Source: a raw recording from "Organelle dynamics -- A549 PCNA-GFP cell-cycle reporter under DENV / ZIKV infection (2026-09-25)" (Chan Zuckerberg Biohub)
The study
Live A549 human lung adenocarcinoma cells, endogenously tagged with PCNA-GFP, were left uninfected (well C2) or infected with Dengue (C3) or Zika virus (C4), both at MOI 5, with 70,000 cells seeded per well. They were imaged in 3D on the mantis label-free and light-sheet microscope, 33 fields per condition. PCNA marks DNA replication foci and serves as a cell-cycle (S-phase) reporter.

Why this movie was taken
It is one of the Zika fields, part of a systematic collection for comparing cells and their cell cycle across conditions; it was not chosen for what it shows. Left: PCNA-GFP (white), a projection that may not span the full cell depth, shown at gamma 0.55 with fixed contrast; the brightest parts can saturate. Right: label-free phase of the same field, a single plane. No channel reports which cells are infected. 91 frames, 30 min apart, from 3 to 48 h after infection; virus was added before filming began. Scale 0.227 µm per pixel. No correction for bleaching, drift or focus was added. Fields of one well may overlap, so they are not independent replicates.

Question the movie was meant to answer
How, if at all, do the PCNA signal, cell-cycle progression and cell appearance change over this period in a Zika-exposed culture, compared with uninfected and Dengue-infected wells?

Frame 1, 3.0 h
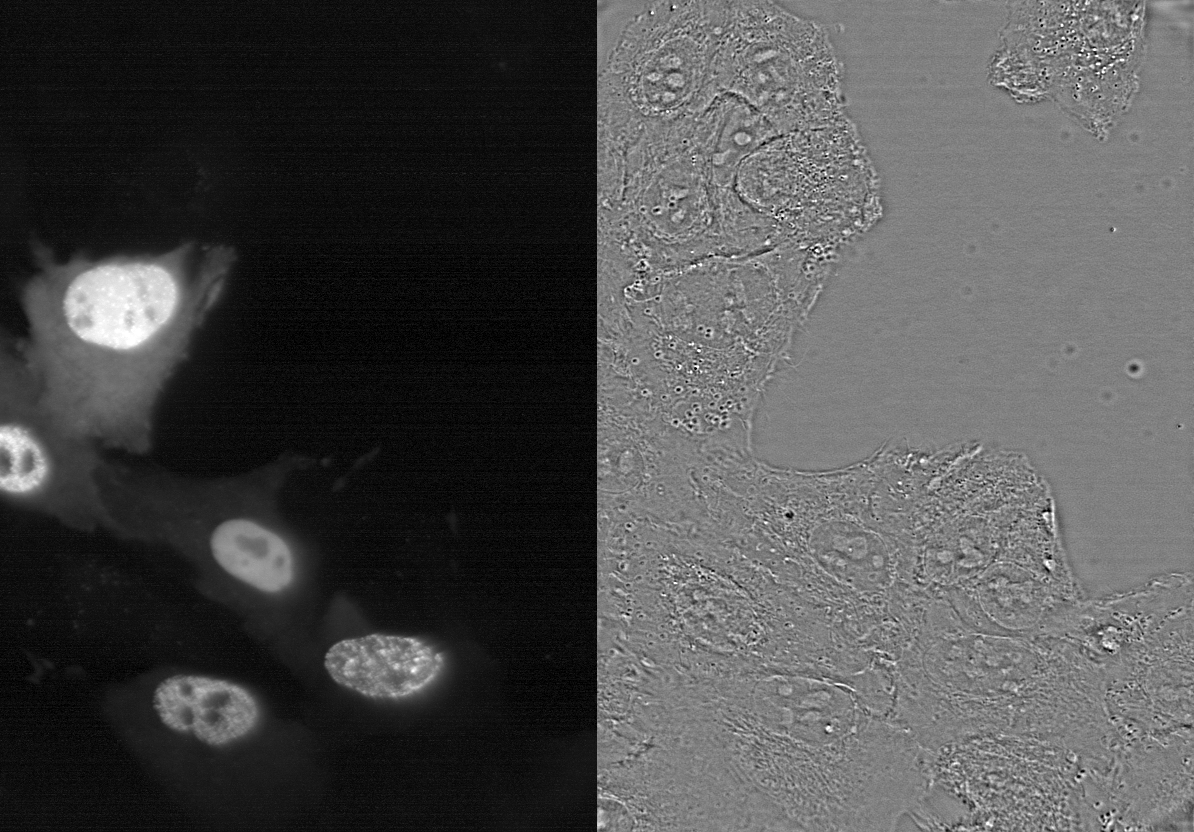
These A549 cells form a patchy epithelial sheet bordering open substrate. PCNA, the sliding clamp that holds DNA polymerases on their template, is tagged at its own gene. It is diffuse in the nucleus in G1 and G2 and gathers at replication sites in S phase, so its pattern reports cell-cycle position. Only five nuclei show clear PCNA-GFP, while phase reveals many more cells with nuclei and nucleoli, so the reporter follows only a subset, probably because many cells lack detectable tag.

The labelled cells are out of step with each other. The central nucleus is smooth apart from dark nucleoli, fitting G1 or G2, which one frame cannot separate. The lower two and the one at the left edge are textured with foci, indicating ongoing DNA synthesis. The uppermost cell has an unusually large nucleus, about 400 µm² against 240-320 µm² in the other fully visible ones, and much cytoplasmic PCNA. Its scattered puncta are resolvable but weak against a very strong diffuse pool, so they could be residual replication sites or repair, and its stage is uncertain.

Zika is a positive-strand RNA virus that replicates on ER membranes in the cytoplasm, so any effect on PCNA would be indirect. At 3 h, entry and early translation are probably under way. The cells are spread and attached, some with vesicle-rich cytoplasm, but nothing here identifies infection. The test is whether they continue cycling and keep this form.

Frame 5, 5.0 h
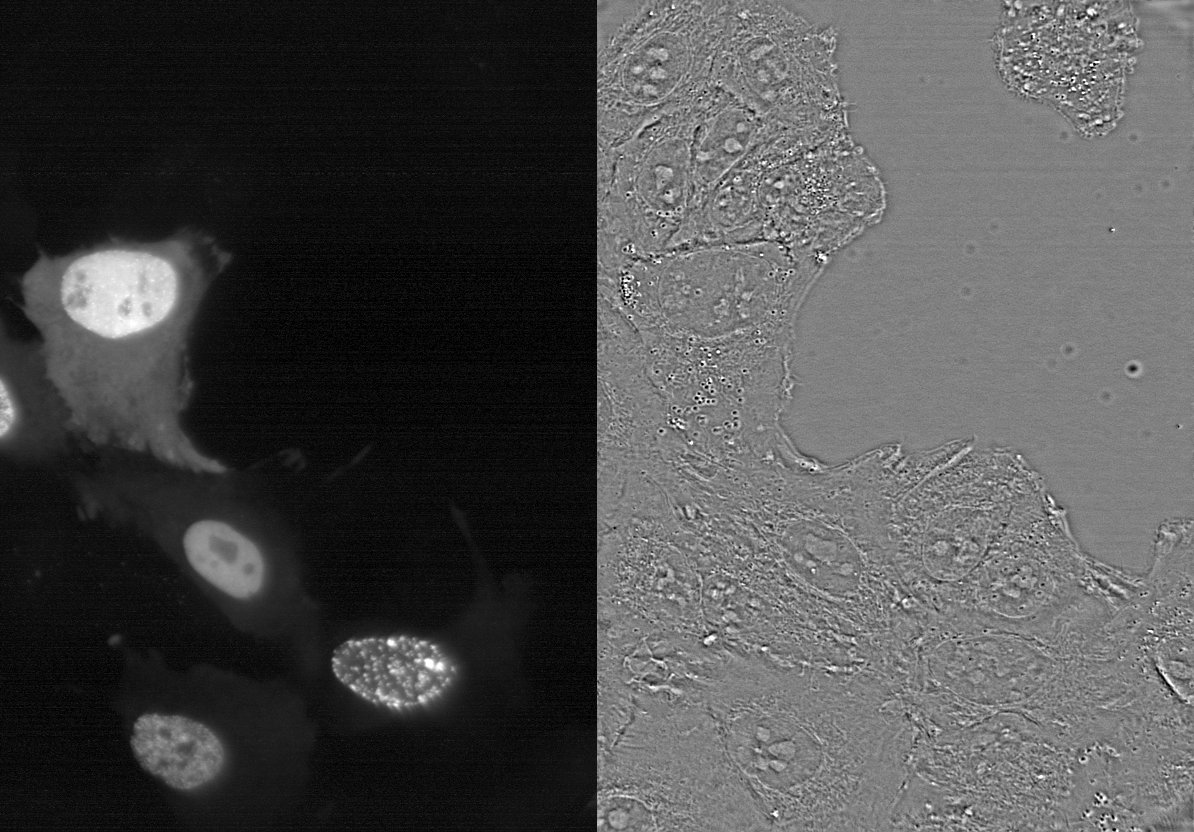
Unlabelled cells in this culture are still dividing. The vesicle-rich cell at the sheet's edge rounds up by 3.5 h, held by retraction fibres, blebs at 4.0 h, then respreads, with two nuclei now visible where it stood. A second cell, in the lower sheet, rounds into a pinched, blebbing shape at 4.0 h and leaves a likely daughter pair. The isolated cell probably divides too, appearing as two rounded bodies at 4.5 h and flattening again by 5.0 h. Rounding and recovery within about an hour or less fit mitosis rather than virus-induced death, although infection status remains unknown.

The lower-right labelled cell advances through S phase: its fine PCNA texture resolves into fewer, larger, brighter foci, as expected when replication shifts from early euchromatin to later heterochromatin. Its lower-left neighbour stays finely textured, perhaps in early S. The central nucleus remains smooth. The uppermost nucleus keeps its scattered weak puncta through 5.0 h in nearly unchanged number, so whatever sites they mark are still active.

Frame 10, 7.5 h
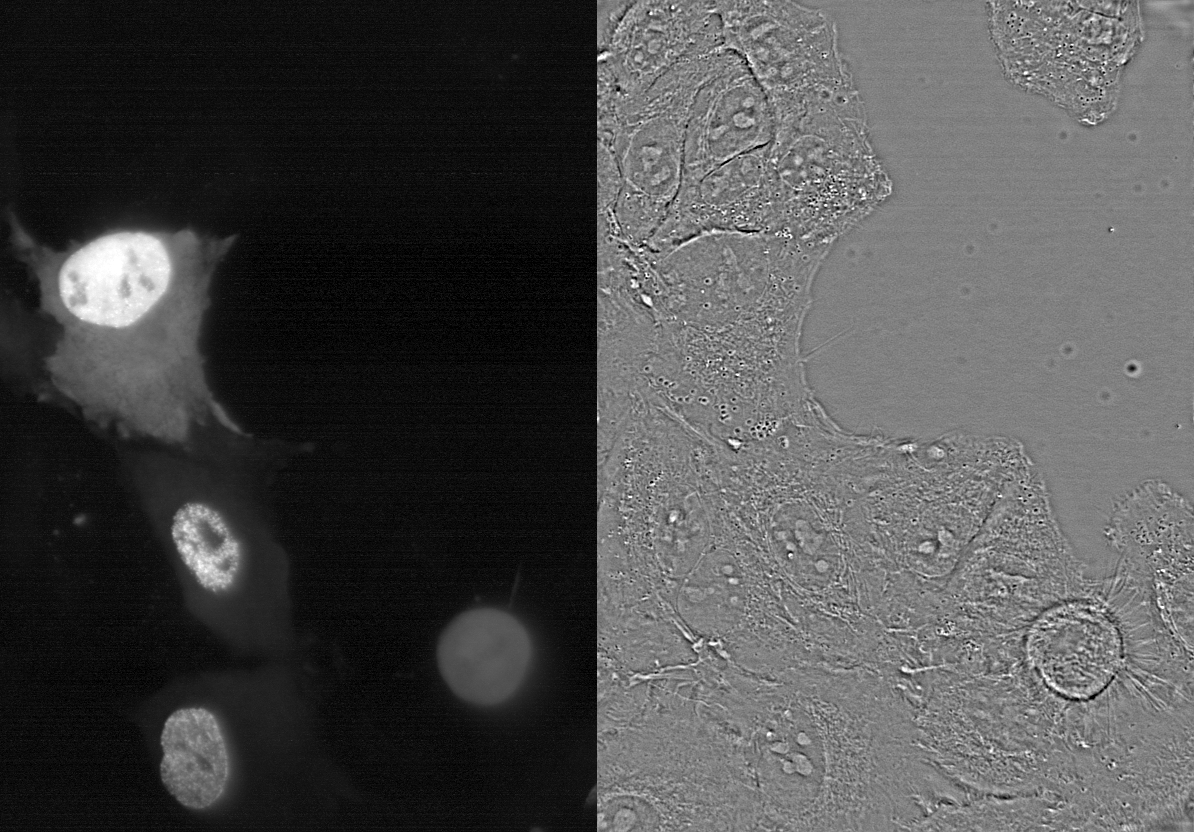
Two labelled cells cross cell-cycle boundaries. The lower-right cell finishes S phase: its large PCNA foci are almost gone by 5.5 h, leaving a smooth nuclear pool with a few residual puncta, as expected when clamps are unloaded after replication. After about two hours in this G2-like state, it is in mitosis by 7.5 h, a round cell on retraction fibres. PCNA now fills it more dimly with no nuclear boundary, because envelope breakdown lets the nuclear pool mix with cytoplasm. A faint darker band may be chromosomes excluding PCNA.

The central cell enters S phase. Its nucleus is smooth through 6.0 h, speckles at 6.5 h and is crowded with bright foci by 7.0 h, consistent with clamps loading as origins fire. It was therefore most likely in G1, settling the earlier ambiguity. Its lower-left neighbour stays finely textured, still replicating.

Both S-phase entry and progression to mitosis remain possible in this Zika-exposed well, though these cells may not be infected.

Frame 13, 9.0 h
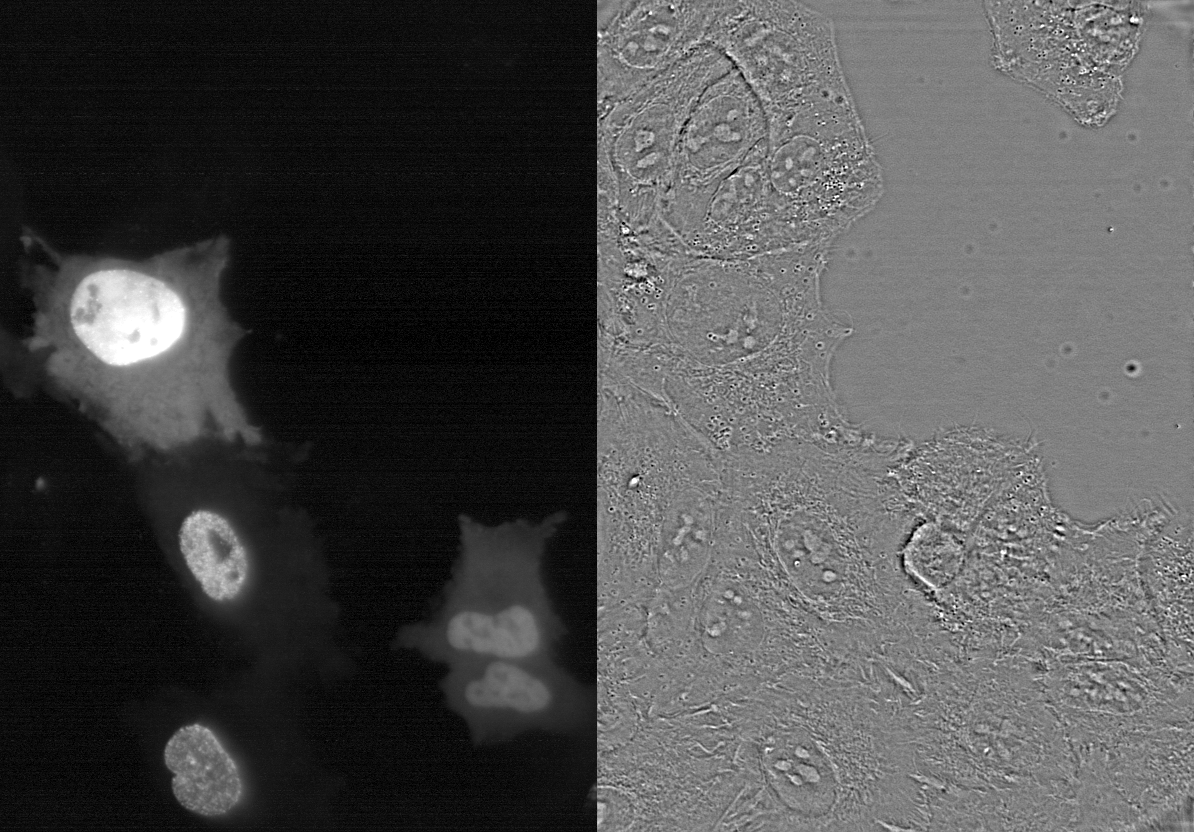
The lower-right labelled cell completes mitosis. By 8.0 h it has split into two blebbing bodies, still with diffuse PCNA, and by 8.5 h PCNA is concentrated in two daughter nuclei. That recovery shows that envelopes have re-formed and nuclear import has resumed. The daughters flatten by 9.0 h, and their lobed nuclei are smooth and free of replication foci, consistent with early G1. Considerable PCNA remains in their cytoplasm, perhaps because import is incomplete.

An unlabelled neighbour rounds up at 8.0 h and is no longer a rounded oval by 8.5 h, where a cleft between two textured areas suggests division. The curved, raised border at 9.0 h could be a daughter or another cell, so I leave it open.

The central cell stays in S phase, its coarse foci giving way to a finer, more even pattern in a slightly larger nucleus, probably as more origins fire. The lower-left cell is still replicating. The uppermost cell extends transient protrusions along its free edge. Its nuclear puncta thin out from 8.0 h and almost disappear from the unsaturated part by 9.0 h, as if its last replication or repair sites were finishing.

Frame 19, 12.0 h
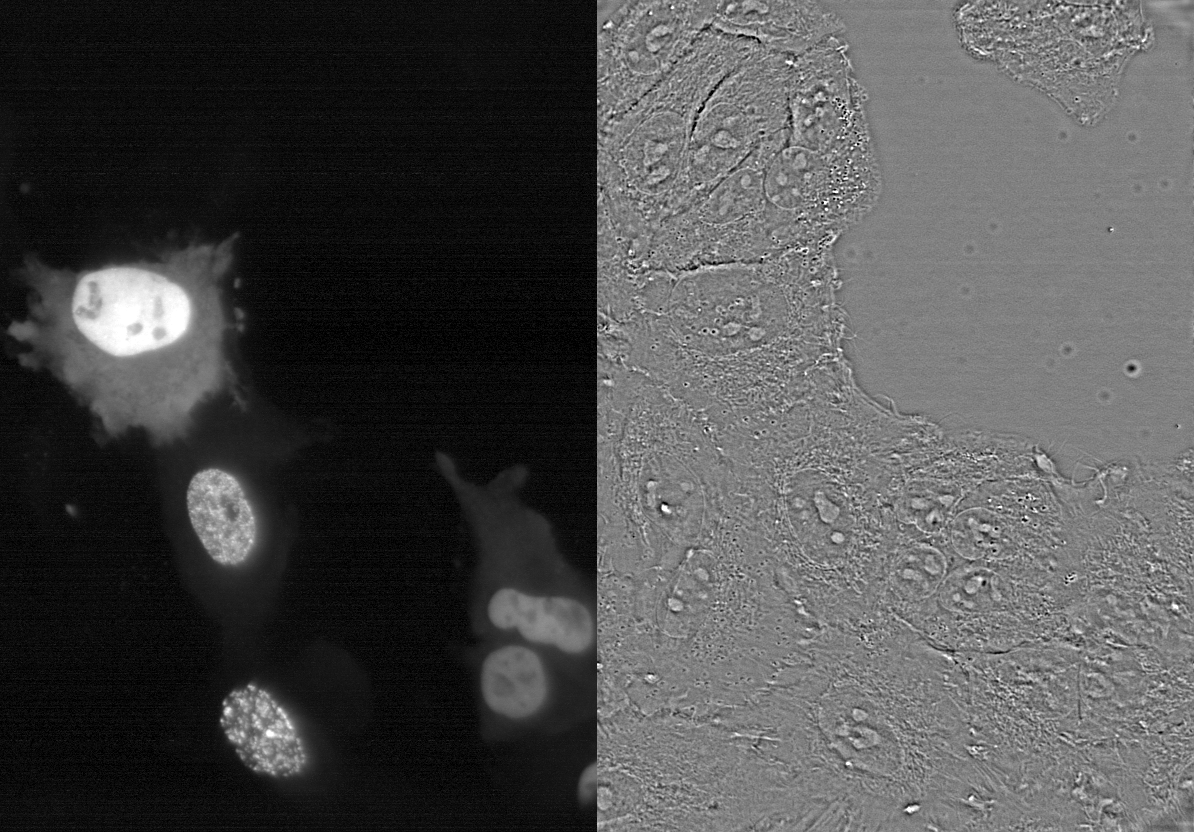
The lower-left labelled cell moves deeper into S phase. Its PCNA stays finely textured until about 10.5 h, then from 11.0 h gathers into fewer, brighter foci, some clustered by 12.0 h, as expected when replication shifts toward later-replicating heterochromatin. It has been replicating for at least 9 h, still within the roughly 11-15 h that labelled cells in the uninfected well need for S phase. The central cell, about 5.5 h into S, keeps its many small foci.

The two labelled daughters remain without foci, fitting G1. The lower nucleus rounds out from its lobed shape while the upper one stays pinched, and the cytoplasm extends toward the free edge. PCNA persists there 3.5 h after division, so incomplete import alone explains it less well; a standing cytoplasmic pool is likely.

Unlabelled cells keep dividing: a rounded pair appears in the upper sheet at 10.5 h and respreads by 11.0 h. The raised border left open at 9.0 h flattens by 9.5 h, and four nuclei now cluster there, supporting a daughter. The uppermost nucleus is smooth wherever it is not saturated from about 10.5 h; together with its large size this fits a G2-like state after replication, but G1 is not excluded. No cell death is evident.

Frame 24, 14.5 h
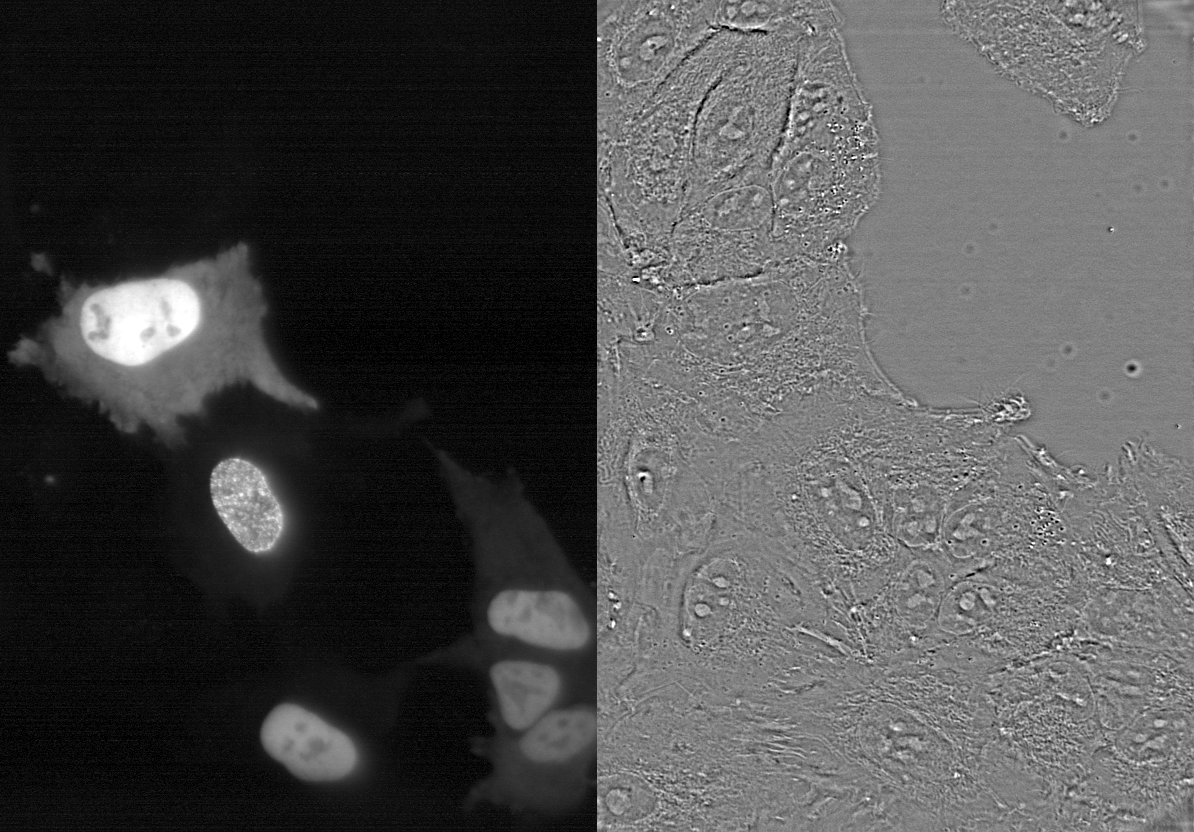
The lower-left labelled cell finishes S phase. At 12.5 h its PCNA is concentrated in sparse, bright late-replication foci; by 13.0 h it is a smooth nuclear pool with dark nucleoli, and it stays so. Clamp unloading thus completes within about half an hour, after at least 9.5 h of replication, and the cell is now probably in G2. The central cell, about 8 h into S, remains crowded with fine foci, some now along the nuclear rim, which may mark a move toward mid-S.

Another labelled cell, at the lower-right corner, divides. Its nucleus gives way to dim, diffuse PCNA by 13.0 h; a rounded, blebbing body follows at 13.5 h, and by 14.5 h a flattened cell has a smooth nucleus. This recovery fits mitotic exit rather than death; the sister probably lies outside the field.

The earlier daughters still lack foci, consistent with G1 6 h after division; the upper nucleus loses its pinch while the lower becomes triangular, perhaps squeezed by the spreading newcomer. Cycling continues, and infection remains unidentified.

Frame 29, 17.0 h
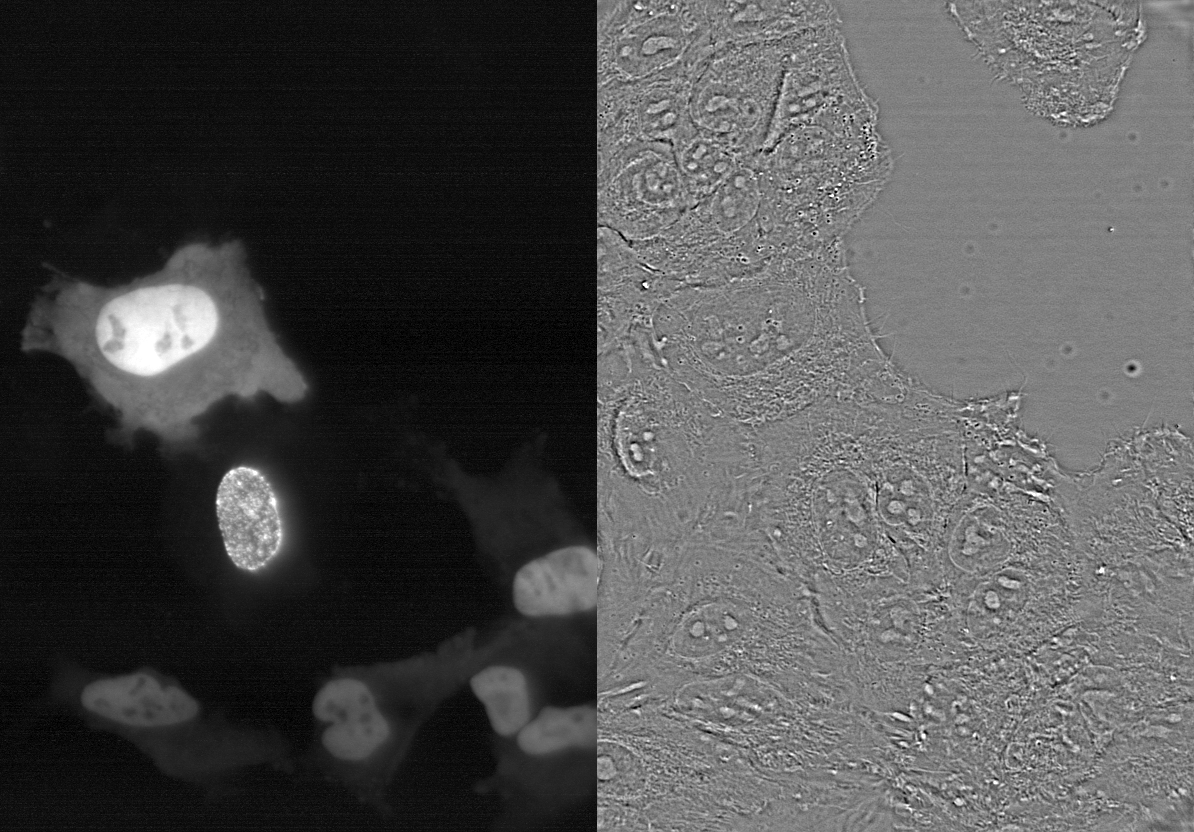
The lower-left labelled cell goes through mitosis, confirming that its smooth PCNA after S phase marked G2. Its nucleus is intact at 14.5 h. By 15.0 h the cell is round on retraction fibres with dim PCNA throughout, and a faint darker band is probably the chromosomes. Two blebbing daughters follow at 15.5 h, and both have nuclei by 16.0 h. As they spread apart, PCNA grows stronger in the nuclei relative to the cytoplasm, as expected from continuing import. The nuclei lack foci, fitting early G1, and one is deeply indented. G2 lasted about two hours, like the earlier labelled cell.

The central cell is still replicating after about 10 h, its foci somewhat coarser and brighter at the rim, supporting mid-S. The older daughters remain without foci about 9 h after division.

In the upper sheet, unlabelled cells briefly round up at 15.0 and 15.5 h and flatten again; division is likely, but I cannot pair the daughters. No cell visibly dies, and infection remains unidentified.

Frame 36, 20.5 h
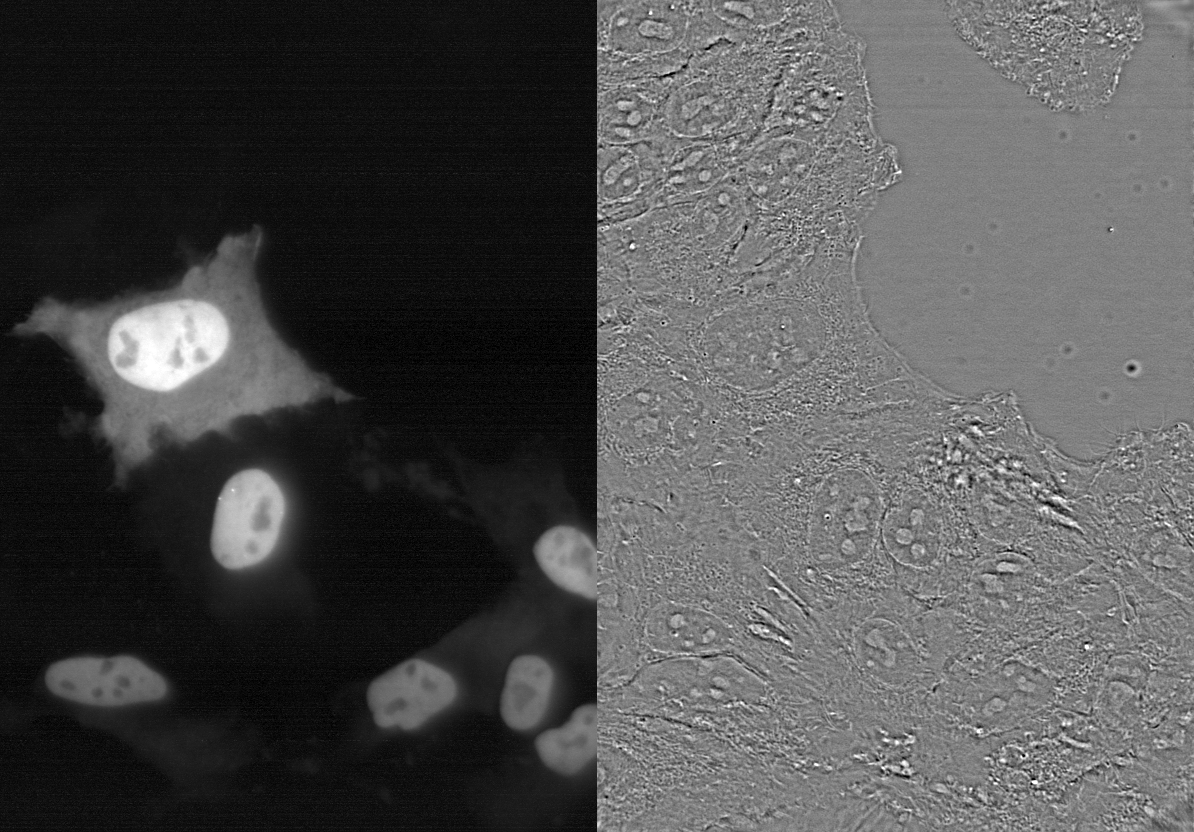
The central labelled cell finishes replicating its genome. Its PCNA foci coarsen slowly through 18.0 h, and by 19.0-19.5 h they are large, bright clusters in the interior and along the nuclear rim, the late-S pattern of heterochromatin replication. By 20.0 h nearly all are gone, leaving a few rim puncta that dwindle further by 20.5 h, probably the last sites to finish. As the foci vanish, the nucleoplasm between them brightens and the nucleoli stand out as dark gaps, so the clamps are probably released into the soluble pool rather than destroyed. The cell is now probably in early G2.

Its S phase lasted about 13.5 h. Labelled cells in the uninfected well take roughly 11-15 h, so this is ordinary for these cells under these imaging conditions and gives no sign that the Zika exposure slowed replication.

The older daughters still show no foci about 12 h after division, longer than the 4-10 h in which many uninfected daughters restart replication. The younger pair also lacks foci, and its deeply indented nucleus rounds out. The uppermost nucleus stays smooth, now about 10 h after its puncta faded, without entering mitosis. No cell visibly dies.

